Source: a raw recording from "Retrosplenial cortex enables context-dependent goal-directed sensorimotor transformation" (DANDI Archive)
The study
The authors ask how context changes the flow of cortical activity from sensation to movement. Thirsty head-fixed mice learn to lick after a whisker deflection in one of two background noises; in some sessions a blue laser is aimed at one cortical site per trial.

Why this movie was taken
It is one of many sessions, not chosen for its content. Awake mouse PB206, probably without ChR2 (light-only control; genotype inferred). Widefield jRGECO1a fluorescence through the skull, left dorsal cortex; brighter means more population calcium. Shown is dF/F, -2.4% (black) to +8.2% (white), without haemodynamic, motion or bleaching correction; blood volume also alters brightness. A bright spot under the laser would be a light artefact. Anterior right, lateral up, midline at bottom; top right corner is outside the brain. 0.1 s per frame, 27.8 µm pixels. Four 5 s trials in brown noise are joined, so the picture jumps every 5 s. No lick responses recorded. 1.0 s: no stimulus, laser at x 38%, y 31%. Whisker deflections: 6.0 s (laser 61, 17), 11.0 s (laser off left edge), 16.0 s (laser 27, 17). Laser lasts 1 s. Approximate positions: whisker S1 (36,42), S2 (34,26), whisker motor (70,81), retrosplenial (43,90).

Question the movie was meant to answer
Does cortical fluorescence change around whisker deflections or laser light, where and when?

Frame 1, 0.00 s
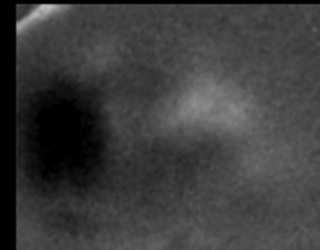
The dorsal cortex of an awake mouse is seen here through the skull. Its neurons express jRGECO1a, which brightens when calcium enters during spiking and depolarisation, so each pixel pools many cells and their processes, weighted toward the superficial layers. A whisker deflection normally travels through brainstem and thalamus to whisker S1. In other work, S2 and whisker motor cortex follow within tens of milliseconds, so at 0.1 s per frame their order may blur. Trained mice can turn this signal into licking, and the study asks how noise context changes that route. The first trial has no whisker stimulus, only light aimed near whisker S1/S2; if this mouse lacks ChR2, the light should not drive inhibitory neurons, making it a control.

One second before the laser, the cortex is already unevenly active. A lateral frontal area, anterior to whisker S1 and probably orofacial sensorimotor cortex, sits moderately above baseline, perhaps because of spontaneous face or mouth movement. A posterior region, probably visual cortex, is at or below the display floor, consistent with reduced local activity or with more blood absorbing light. Whisker S1, S2 and whisker motor cortex show no distinct focus, so later responses will ride on this ongoing pattern.

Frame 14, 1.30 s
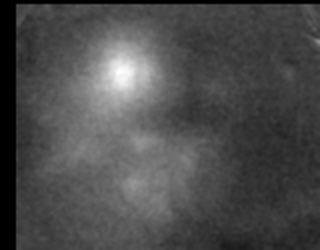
Before the laser, the cortex runs through fast activity of its own, reversing from one 0.1 s frame to the next. The patch anterior to whisker S1, probably orofacial or limb sensorimotor cortex, vanishes at 0.1 s, returns stronger at 0.2 s (about 4%), breaks into smaller foci at 0.4 s and is below baseline by 0.6 s. The posterior dip clears at 0.1 s, nearly clears again at 0.4 s, falls back to the display floor each time, then fades from 0.7 s. Blood volume usually changes over about a second or more, so these swings weaken the earlier blood explanation and favour changing population activity. In other work, large 1–5 Hz fluctuations shared by many cortical neurons mark quiet wakefulness [PMC6063730], which may be this mouse's state.

After laser onset, a focus appears at the aimed site near S1/S2 and brightens from 1.1 to 1.3 s. With no whisker input, its match to the beam favours a light artefact; blue light photoswitches jRGECO1a, raising its fluorescence without calcium [PMC4846379]. A local calcium contribution cannot be excluded.

By 1.3 s, posterior and medial cortex also rise moderately, by about 1–3%. Spontaneous arousal, movement or seeing the light could explain this; a brief change at the corner outside the brain hints at movement, which could also add false signal.

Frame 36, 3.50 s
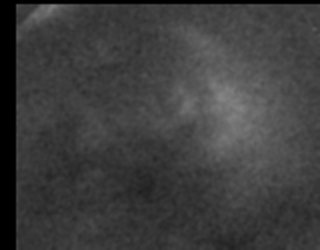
The focus at the aimed site near S1/S2 lives and dies with the laser: it stays near the display ceiling through 2.0 s, falls to about a third of its excess over the surrounding cortex by 2.2 s, is a faint remnant at 2.4 s and is gone by 2.8 s. Without a whisker stimulus, this supports a light artefact. The remnant could be photoswitched jRGECO1a relaxing or local calcium clearing, which these frames cannot separate.

The rest of the cortex keeps its own rhythm. As the earlier posterior and medial activity shrinks, a lateral frontal band, probably orofacial sensorimotor cortex, rises from 1.7 s, drops out briefly at 2.2 s while activity reaches cortex just anterior to whisker S1, and returns to peak with a second focus beside it at 2.6 s. At 2.8 s the pattern reverses, with medial cortex active and the frontal band low, then the band rises again from 3.1 s and holds to 3.5 s. Because these swings outlast the light, spontaneous switching between networks, perhaps tied to face or body movement, explains them better than direct laser drive. Whisker motor cortex shows no distinct focus in step with the light.

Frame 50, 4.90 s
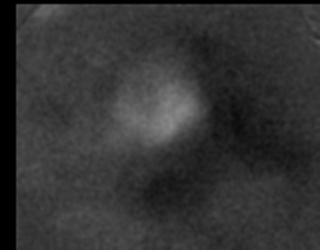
Without whisker input or laser light, the sensorimotor cortex swings from suppression to strong activity, and the active zone then moves back and forth before ending near whisker S1. The lateral frontal band fades by 3.7 s. A dip opens between it and whisker S1 at 3.8 s and reaches the display floor at 4.0 s, with a second dip in anterolateral motor cortex. This probably reflects a brief drop in ongoing firing. One frame later, at 4.1 s, the frontal band has already rebounded by more than 4%, and by 4.2 s it exceeds its earlier level, alongside a small medial focus. At 4.3–4.4 s the activity extends posteriorly over the territory that had been suppressed, at 4.5 s it is frontal again, and from 4.7 s it concentrates posteriorly. At 4.9 s it reaches the anterior part of the whisker S1 region while the frontal band is low.

The return at 4.5 s argues against a single wave travelling backward; face and limb areas taking turns, perhaps with movement and its sensory feedback, fits better, but without behavioural data it is not established. Such fast reversals are hard to attribute to blood volume alone. Any later whisker response must stand out against spontaneous changes this large.

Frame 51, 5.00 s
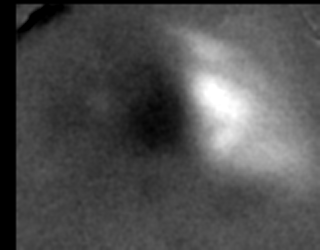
The second trial opens with the lateral frontal cortex already strongly active, a full second before the whisker deflection and laser at 6.0 s. Because trials are joined here, the apparent switch from the previous frame is not a 0.1 s event and says nothing about activity spreading from one zone to the other.

An oblique band, probably orofacial sensorimotor cortex, reaches the display ceiling at its core and extends anteromedially, stopping short of the whisker motor focus. Just posterior to it, the territory bordering whisker S1 is near the display floor, possibly through lower firing or more blood absorption. This sharp opposition repeats the pairing seen in the first trial, strengthening the idea of alternating networks. Face or jaw movement without a recorded lick could drive it; the dark posterior-lateral rim hints at displacement, though that alone would hardly produce so broad a band.

The coming laser site lies on the band's lateral flank, so its starting level is not quiet.

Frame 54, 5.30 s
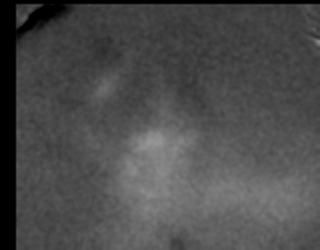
The frontal network shuts down and weaker activity appears in central and medial cortex, all before any whisker deflection or laser. The probable orofacial band falls from about 6.5% to 3.5% by 5.1 s, leaves only a trace at 5.2 s and is near baseline at 5.3 s. Local firing probably dropped sharply. Halving in 0.1 s is quicker than blood volume, and quicker than the roughly 0.4 s half-decay of jRGECO1a after a visual stimulus in mouse V1 [PMC4846379]; firing below its usual level could steepen the fall, or a shift of the brain, hinted at by changes at the frontal edge, could add to it.

The suppressed territory beside whisker S1 recovers meanwhile, with a small focus at 5.2 s. By 5.3 s a broader, moderate patch lies medial to it, perhaps in limb or trunk cortex, and a diffuse frontal strip now covers whisker motor cortex. A faint focus also appears between whisker S1 and S2. Self-initiated whisking or body movement could recruit these areas, but is unverified.

The coming laser site has returned near baseline, so its earlier elevation may not persist to 6.0 s.

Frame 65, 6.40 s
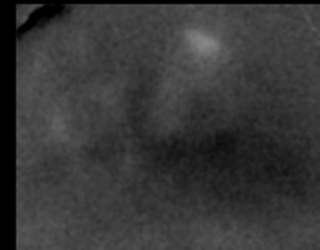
The sensorimotor cortex is still changing quickly when the whisker deflection arrives, and no strong whisker response stands out. Before it, the medial patch fades while the territory anterior to whisker S1 dips at 5.5 s, rebounds by 5.7 s and forms a focus at 5.8 s. By 6.0 s an oblique frontal band, probably orofacial cortex, is active again, with weaker patches behind it.

Whisker S1 then brightens slightly, from about 0.5% before the stimulus to 1.7% at 6.1 s, and falls back by 6.4 s. Its timing makes a weak sensory response plausible. The signal there was already creeping up before 6.0 s, however, and cortex posterior to S1, probably visual or parietal, rises more (to about 2.4%) in the same frame, so seeing the laser or spontaneous activity could explain the whole patch.

The frontal band gives way to a dip from 6.1 s, flickers back at 6.3 s, and by 6.4 s the dip spreads medially toward whisker motor cortex, perhaps through reduced firing after the stimulus or another spontaneous reversal. A compact focus at the aimed lateral frontal site, distinct from 6.1 s, fits the light artefact seen in the first trial.

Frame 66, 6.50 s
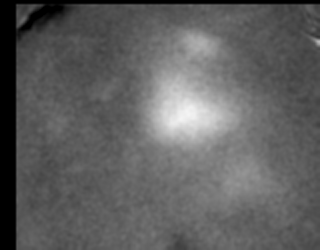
The sensorimotor cortex switches abruptly from suppression to strong activity half a second after the whisker deflection. A large focus forms anterior to whisker S1, probably in forelimb or orofacial cortex, and nears the display ceiling within one frame. So steep a rise suggests many neurons firing together, since blood volume usually changes more slowly. Whisker S1 itself forms no matching peak. In other work the first whisker response there comes within tens of milliseconds, so this is more likely late activity, perhaps from face or forelimb movement and its sensory feedback, evoked or spontaneous.

A weaker patch just anterolateral to whisker motor cortex replaces the dip there, and most of the cortex brightens modestly. New distortion at the anterior-lateral corner, outside the brain, supports movement, which may also add false signal. The focus at the laser site remains separate, so direct light does not readily explain the larger one. The dip-then-surge resembles the unstimulated sequence at 4.0–4.7 s, so whisker causation remains unproven.

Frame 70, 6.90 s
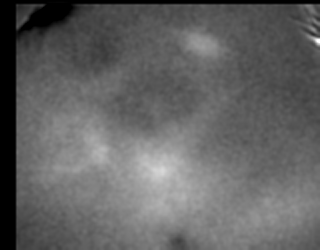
Activity leaves the sensorimotor focus anterior to whisker S1 and builds in whisker motor cortex and in more medial and posterior cortex. The focus is still strong but smaller at 6.6 s, when patches emerge posteromedial to it, probably in limb or trunk cortex, and across medial frontal cortex, where whisker motor cortex peaks near 4%. By 6.7 s the original focus has lost half its height, and by 6.8 s it no longer stands out from its surroundings, so local firing probably fell sharply. The posteromedial focus then strengthens through 6.9 s, joined by a second between whisker S1 and midline, probably in parietal or anterior visual cortex.

Connected areas may be recruited in turn, or a wave may spread. The whisker motor rise would fit whisking, which was not recorded. Growing distortion at the image corners supports body movement, whose sensory feedback could drive limb cortex but whose displacement could add false signal. The late timing argues against a first whisker response, and whisker S1 stays nearly level at about 1.5%. The laser-site focus persists independently, consistent with a light artefact.

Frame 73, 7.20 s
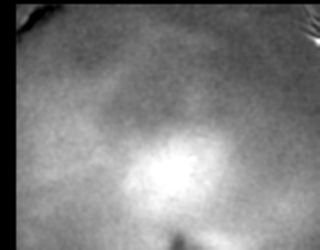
Neurons in medial sensorimotor cortex, probably hindlimb or trunk territory, now fire together in the strongest event so far in this trial, 1.2 s after the whisker deflection. The focus that strengthened by 6.9 s first softens and broadens at 7.0 s, recovers over a wider area at 7.1 s, then jumps to the display ceiling over about 1 mm² by 7.2 s. It expands anteriorly toward limb motor cortex, and whisker motor cortex more than doubles between 7.0 and 7.2 s, while whisker S1 rises only slightly and without a peak. This is too late for a first whisker response. A self-initiated body or limb movement with sensory feedback is more likely: in other jRGECO1a mice, hindpaw cortex and visual cortex activate at the start of running [PMC10592480]. The distortion at the corner agrees with movement.

The probable parietal-visual patch broadens as its small focus dissolves, and a strip beside the midline, near medial frontal cortex, brightens. The more general rise could be arousal or motion signal.

The laser-site focus fades at 7.1 s and is gone by 7.2 s, as expected for a light artefact. Light-off is a weak explanation for the surge, since the medial focus had been building since 6.6 s, with the laser still on.

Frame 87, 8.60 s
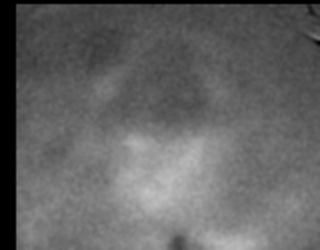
Neurons in the probable hindlimb-trunk sensorimotor cortex stay strongly active for about a second, in two bouts, before their activity winds down. The core at the display ceiling shrinks from about 1 mm² at 7.2 s to 0.1 mm² at 7.5 s while shifting slightly posteromedially, then expands to nearly 2 mm² at 7.7 s, so renewed firing probably followed the first surge. Whisker motor cortex, the strip beside the midline, probably medial motor cortex, and posterior cortex strengthen with it, as sustained body movement and its feedback might produce. The reversing contrast at the posterior-lateral rim supports movement, with some false signal possible.

The rapid flicker of the earlier frames has stopped: the pattern now changes smoothly, as expected when movement and arousal damp slow cortical fluctuations [PMC6063730]. From 8.0 s the focus fades, leaving a moderate, patchy remnant by 8.6 s. Firing is probably falling while indicator calcium clears, and delayed blood inflow could absorb light and hasten the dimming.

The territory anterior to whisker S1 rises a little with the general brightening but stays low beside its neighbours. A small streak near the posterior S1/S2 border persists through 8.6 s; it lies where a faint focus appeared at 5.3 s, before the stimulus, so it is unlikely to be a whisker response.

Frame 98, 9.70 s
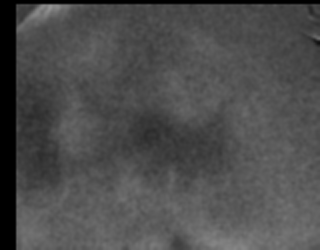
The strong hindlimb-trunk event finishes, and the sensorimotor cortex falls into a quiet phase. The remnant fades through 9.0 s and is barely distinct by 9.3 s, consistent with declining firing and clearing indicator calcium. As it fades, two small foci appear at 9.2–9.3 s medial and posteromedial to whisker S1, while a frontal band, probably orofacial or limb motor cortex, rises weakly, peaks as a patch at 9.5 s and is lost by 9.7 s. These are probably brief spontaneous recruitments.

At 9.7 s two territories dim together: cortex between whisker S1 and whisker motor cortex, and posterior-lateral cortex, probably visual. Delayed blood inflow after the surge could contribute, but the posterior dip deepens within 0.2 s and the central one lies anterolateral to the earlier peak, favouring reduced firing. The posterior-lateral rim has stayed bright since 8.8 s, as if the brain settled into a new position after movement.

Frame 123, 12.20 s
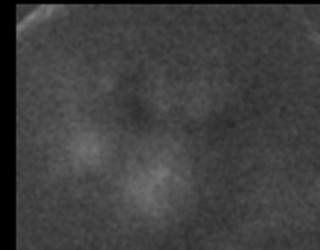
Probable visual cortex first falls into a sharply bounded dip at 9.8–9.9 s, while the quiet phase ends. The third trial begins at 10.0 s, so its loss there is a trial join, though a smaller posterior dip lingers to 10.7 s. The sensorimotor cortex then goes through another self-generated swing that starts before the whisker deflection at 11.0 s. Twin foci arise anterior to whisker S1 at 10.5 s, probably in orofacial or forelimb cortex, and a strong focus appears there at 10.9 s. By 11.0 s activity lies farther posterior and the frontal band is suppressed.

After the deflection this focus, about 1.4 mm anterior to whisker S1, climbs to roughly 5% at 11.1–11.3 s and becomes an oblique strip at 11.4 s before collapsing. The stimulus may have boosted it, but it was already under way, and whisker S1 itself stays flat near 1%. A patch near whisker motor cortex strengthens to about 2% at 11.3 s, perhaps through whisking or the stimulus.

A posterior focus, probably visual or parietal cortex, persists through the laser. Hindlimb-trunk cortex flares with it at 12.0 s, just after a disturbance at the corner outside the brain that suggests movement, and both are already fading at 12.2 s. This is again too late for a first whisker response.

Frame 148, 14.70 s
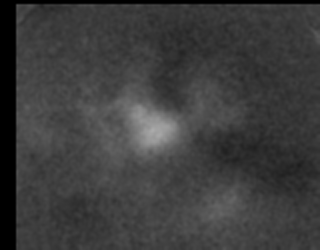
With the whisker deflection and laser over, the cortex keeps generating large swings of its own. The posterior and hindlimb-trunk foci vanish by 12.6 s. Cortex anterior to whisker S1, probably forelimb or orofacial, then flickers: active at 12.8 and 13.0 s, dipping at 12.9 and 13.1 s, strongest at 13.3 s (about 3%), and replaced by a frontal dip at 13.4 s. The frontal band recovers by 13.9 s and stays moderately active at 14.1–14.3 s.

At 14.3 s probable visual cortex falls below the display floor across a sharply bounded oval. The suppression spreads: by 14.5 s it covers whisker S1, the territory anterior to it and the frontal band, so much of the sensorimotor cortex probably falls silent within 0.2 s. At 14.6 s the band rebounds while visual cortex dips again, and by 14.7 s visual cortex is back near baseline. Such reversals favour synchronous changes in firing over blood volume, perhaps brief down states; motion could add to them.

By 14.7 s the band has faded and activity is concentrated anteromedial to whisker S1, probably in limb cortex, with a weaker patch at whisker motor cortex. Whisking or limb movement could recruit both. This suppression followed by a surge resembles 4.0–4.2 s, supporting a recurring spontaneous pattern.

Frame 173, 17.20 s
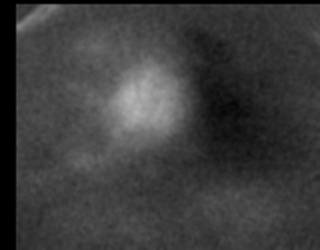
The sensorimotor cortex swings between suppression and strong activity every few tenths of a second around the fourth trial's whisker deflection. The trial begins at 15.0 s, so the preceding change is a join. Probable visual cortex is suppressed repeatedly from 14.8 s, most widely at 15.8 s, while cortex anterior to whisker S1 is active; by 15.9 s that cortex and the frontal band are deeply suppressed instead.

When the whisker moves at 16.0 s this dip is still present. By 16.2 s the frontal, probably tongue/jaw, territory surges to about 6% and whisker S1 rises to 1.6%, falling back by 16.4 s. A small sensory response is possible, but the surge dwarfs it and resembles the unstimulated rebound at 4.0–4.2 s. After another deep dip at 16.4 s, activity returns frontally at 16.5 s and moves posteriorly, so that whisker S1 and cortex anterior to it are strongly active at 16.7–16.9 s. Both drop at 17.0 s and recover at 17.1–17.2 s, while frontal cortex goes low. These late bouts may reflect whisking or face movement with feedback, delayed sensory processing, or spontaneous rhythm.

The laser-site focus fades within about 0.3 s of light-off, supporting an artefact.

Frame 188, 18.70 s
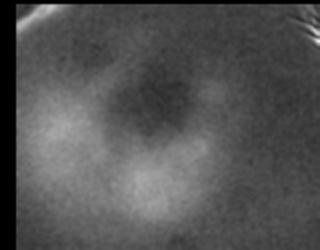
Activity leaves whisker S1 and moves forward before two other territories fire together. The S1 event shrinks to its anterolateral part at 17.3 s; by 17.4–17.5 s a focus stands instead anterior to it, probably in orofacial cortex, reaching about 4%. At 17.5–17.6 s whisker motor cortex and hindlimb-trunk cortex brighten in turn, with distortion at the corner outside the brain, so a brief whisking or body movement is likely. Both fade by 17.8 s, leaving a lull over S1 and cortex anterior to it.

The probable orofacial band is active from 17.9 to 18.3 s beside this suppressed territory and vanishes at 18.4 s. A small focus appears anterior to S1 at 18.5 s. By 18.7 s, probable visual cortex, faintly active since 18.0 s, and hindlimb-trunk cortex reach about 4% together, while the territory anterior to S1 stays low.

This pairing resembles the 7.2 s surge, and strong corner distortion from 18.6 s again suggests body movement, whose feedback, arousal or displacement could contribute; running activates hindpaw and visual cortex in other jRGECO1a mice [PMC10592480]. At 2.7 s after the deflection, it is no first whisker response, and the laser has been off for 1.7 s.

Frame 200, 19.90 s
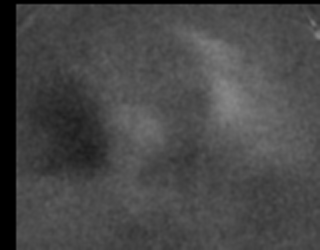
The paired posterior and hindlimb-trunk event winds down while the frontal network takes over, ending in abrupt suppression of probable visual cortex. Hindlimb-trunk neurons peak near 5% at 18.8 s and recruit territory anterolaterally, probably limb cortex, as visual cortex already dims by 18.9 s. Change from frame to frame is now slow, as in the 7–9 s event, fitting an aroused or moving state. A frontal focus appears alongside and extends into the probable orofacial band by 19.1–19.3 s, strengthening at 19.6 s. The suppressed territory anterior to whisker S1 largely recovers by 19.5 s, as the hindlimb-trunk focus weakens. Rim contrast reverses, then fades with this activity, consistent with a movement ending.

Between 19.7 and 19.8 s, visual cortex drops into a sharply bounded dip while a focus forms anterior to whisker S1, and at 19.9 s the frontal band re-emerges. This recalls 14.3 s, but posterior dips also came with low frontal activity at 0.6 and 15.5 s, so the two areas are not tightly coupled. The speed favours synchronous silencing over blood volume, though motion could contribute.

No laser or whisker stimulus coincides. Across the three whisker trials, only small, brief S1 rises at 6.1 and 16.2 s have the right timing for a sensory response, and neither is clear above such spontaneous swings.

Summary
Neurons across this awake mouse's left dorsal cortex express jRGECO1a, so local brightness mainly follows pooled calcium and thus spiking and depolarisation. Whisker input normally reaches S1 through brainstem and thalamus, then S2 and motor cortex. Here, ongoing activity dominated, in two regimes. In the first, a frontal band, probably orofacial sensorimotor cortex, cortex anterior to whisker S1 and probable visual cortex flickered between suppression and surges within 0.1–0.3 s, with or without stimulation (0.0–0.7, 4.0–4.9, 12.8–13.4, 14.3–17.3 s). In the second, probable hindlimb-trunk and posterior cortex rose together, whisker motor cortex sometimes joined them, and change became slow. The largest such event built from 6.6 s, peaked at 7.2–7.9 s and faded by 9.3 s; smaller ones came at 12.0, 17.6 and 18.7–18.9 s. Corner distortion outside the brain accompanied these events, so movement and arousal probably contributed, but behaviour was not available.

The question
Partly. Fluorescence changes around both events, but causation is clear only for laser light. Compact foci follow the beam to its aimed site (about 1.1–2.4, 6.1–7.1 and 16.1–17.2 s) and fade within a few tenths of a second after light-off, as expected from photoswitching of jRGECO1a [PMC4846379]. Whisker deflections produce no clear, repeatable response: whisker S1 rises by roughly 1–1.5% at 6.1 and 16.2 s, is flat at 11.0–11.4 s, and has its strongest activity only at 16.7–17.2 s. The focus at 11.1–11.3 s lay about 1.4 mm anterior to S1 and began before the stimulus. Pooled with three other recordings of light-only mice, S1 averaged +0.8% in five whisker trials with a distant beam and -0.1% in six trials without deflection, which is suggestive but too few to settle. In the same set, probable visual cortex brightened by just under 1% within 0.3 s in all 11 trials with a beam over 2.5 mm away, six of them without whisker deflection, so the mice probably saw the light, although scattered light is not excluded.

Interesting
1. Probable visual cortex dims within sharp borders, often for only one to three frames (0.0, 0.2–0.3, 9.8–9.9, 14.3, 15.8, 19.8 s). The frontal band was active in some dips and suppressed in others, so no fixed pairing is supported. This could be area-wide silencing in quiet wakefulness, or loss of activity included in the baseline. The pattern is fairly certain, the cause is not. Haemodynamic correction and visual-area silicon probe recordings would test it.

2. Posterior and hindlimb-trunk cortex rise together around 7, 12.0 and 18.7 s, and the fast flicker subsides in the two long events. In other jRGECO1a mice, running activates hindpaw and visual cortex and lowers frontal variability [PMC10592480]. Confidence is good for co-activation, moderate for a movement or arousal cause. Body video, pupil tracking and session-wide correlation maps, with motion regressed out, would help.

3. Cortex anterior to whisker S1 dips, then surges within 0.1–0.3 s, with or without whisker input (4.0–4.3, 6.4–6.5, 14.5–14.7, 16.4–16.7 s). This could be rebound from synchronous silence, or movement feedback. Confidence in recurrence is good; a whisker role is unproven. Catch trials sorted by the pre-stimulus state, with paw and face tracking, would separate these explanations.

